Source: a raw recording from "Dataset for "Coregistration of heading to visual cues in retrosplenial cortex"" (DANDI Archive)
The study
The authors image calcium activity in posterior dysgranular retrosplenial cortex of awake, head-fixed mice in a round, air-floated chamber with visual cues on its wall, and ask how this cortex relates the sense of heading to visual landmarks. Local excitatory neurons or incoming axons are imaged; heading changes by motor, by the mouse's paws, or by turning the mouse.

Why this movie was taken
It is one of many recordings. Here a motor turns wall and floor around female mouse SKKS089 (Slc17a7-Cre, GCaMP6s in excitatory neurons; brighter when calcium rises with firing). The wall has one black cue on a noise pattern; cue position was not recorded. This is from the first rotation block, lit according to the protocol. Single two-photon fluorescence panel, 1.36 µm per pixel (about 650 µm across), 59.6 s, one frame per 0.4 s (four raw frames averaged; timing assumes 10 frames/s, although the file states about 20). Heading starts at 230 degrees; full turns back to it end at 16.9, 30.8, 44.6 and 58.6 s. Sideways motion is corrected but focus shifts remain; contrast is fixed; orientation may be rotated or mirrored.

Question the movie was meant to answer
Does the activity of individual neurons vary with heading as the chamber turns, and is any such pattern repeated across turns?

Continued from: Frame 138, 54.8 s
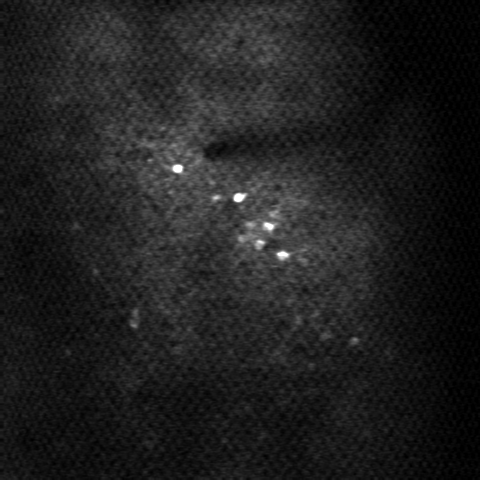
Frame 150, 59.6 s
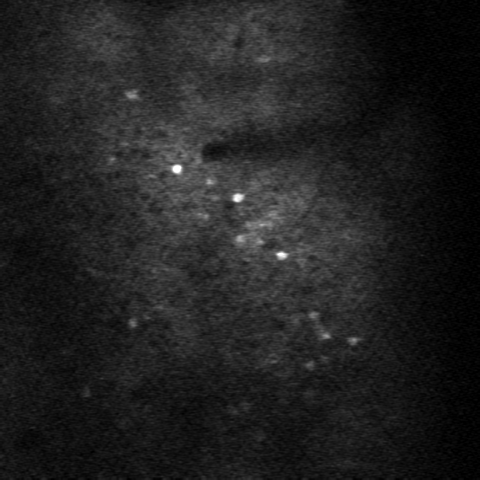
The process-bearing neuron under the shadow keeps firing until the fourth turn ends at 58.6 s, then its calcium begins to fall. Its soma stays near the display limit and its process, probably a dendrite, is clearest at 55.6–57.2 s; by 59.6 s the process is gone and the soma smaller. It was bright near 230 degrees at the end of the third turn, weaker at the very start and after the second turn, and nearly dark at the end of the first, so it shows no steady preference for this heading.

Two central somata fade over about two to three seconds, as expected when spiking stops, while the lowest cell stays bright from 21 to 231 degrees, much as it did over 26–221 degrees in the first turn. A small soma between the tip cell and the process-bearing neuron rises from 56.4 s, peaks near 58.0 s and fades, like a brief burst. It is the neuron that lit at 0.4 s; it was also bright near 206–235 degrees at the end of the second turn but dark at the ends of the first and third. The far-side somata sharpening from 58.0 s may reflect refocusing.

Overall, neurons clearly vary individually, but across the visible somata the pattern over heading is no more alike from turn to turn than expected by chance. More turns at one stable depth would be needed to separate heading from arousal and focus.

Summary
Excitatory neurons in retrosplenial cortex report firing through GCaMP6s, which outlasts the spikes by a second or more. Because the head is fixed while wall and floor turn, heading information probably comes from moving cues and the floor under the paws instead of vestibular input. Sparse neurons fired for seconds at a time, often as close neighbours fell quiet: activity passed through the central group at 5.6–13.2 s and shifted again around 40–46 s and 52–55 s. The imaged depth probably changed near 25 s, stayed different for almost twenty seconds, and returned part of the way near 44–45 s, so many somata vanished or appeared together. Brief shifts came near 4, 14, 23 and 52 s.

Several neurons near the vessel shadow took turns. A soma off its tip was active at 10–24 s, a second, 35 µm away, from about 31 s to the end, the upper neuron below the shadow at 25–46 s, and the lower one at 32–46 and 52–59.6 s. None shows the same response on every turn.

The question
Partly. Individual neurons clearly change during turning, but repetition with heading is not established. Across the visible somata, patterns over heading were no more alike from turn to turn than chance, although depth changes weaken that test. The best candidates are single cells. The dominant starting neuron jumped near 310–320 degrees on three turns but not the fourth. The dendrite-bearing neuron flared near 0 degrees twice, and in turns one and four was bright from about 20 to 230 degrees. A central soma above the lower pair peaked near 60–130 degrees in turns three and four. Turning slowed near 280 and 0 degrees on each turn, and some of these rises followed the chamber speeding up, so motion onset or arousal could mimic tuning. Many more turns, with depth and arousal controlled, are needed.

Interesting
1. The visible set changed between early and late turns, largely in step with depth: of 37 clear early somata, 19 were at background in the middle period and 7 of those returned afterwards. Some turnover may still be neural, through habituation or changing arousal. I am fairly sure that depth explains much of it. Volumetric imaging with a calcium-independent red marker and pupil tracking would separate these.

2. Close neighbours often changed in opposite directions, as at 5.6 and 52.4–54 s. Local inhibition or different inputs could produce this. I am fairly sure that some exchanges are real, but not of the mechanism. Pairwise correlations in focus-stable periods, then mild suppression of inhibitory interneurons, would test it.

3. The second soma off the shadow's tip was dim until about 30 s, jumped by 31.6 s, and then stayed mostly near the display limit through two full turns and a depth change. Fixed strong expression cannot explain that switch, and firing at every heading is not heading tuning. Persistent firing or a slow state change is likelier, with moderate confidence. Unclipped imaging with targeted electrical recording, in stationary and turning chambers, would decide.

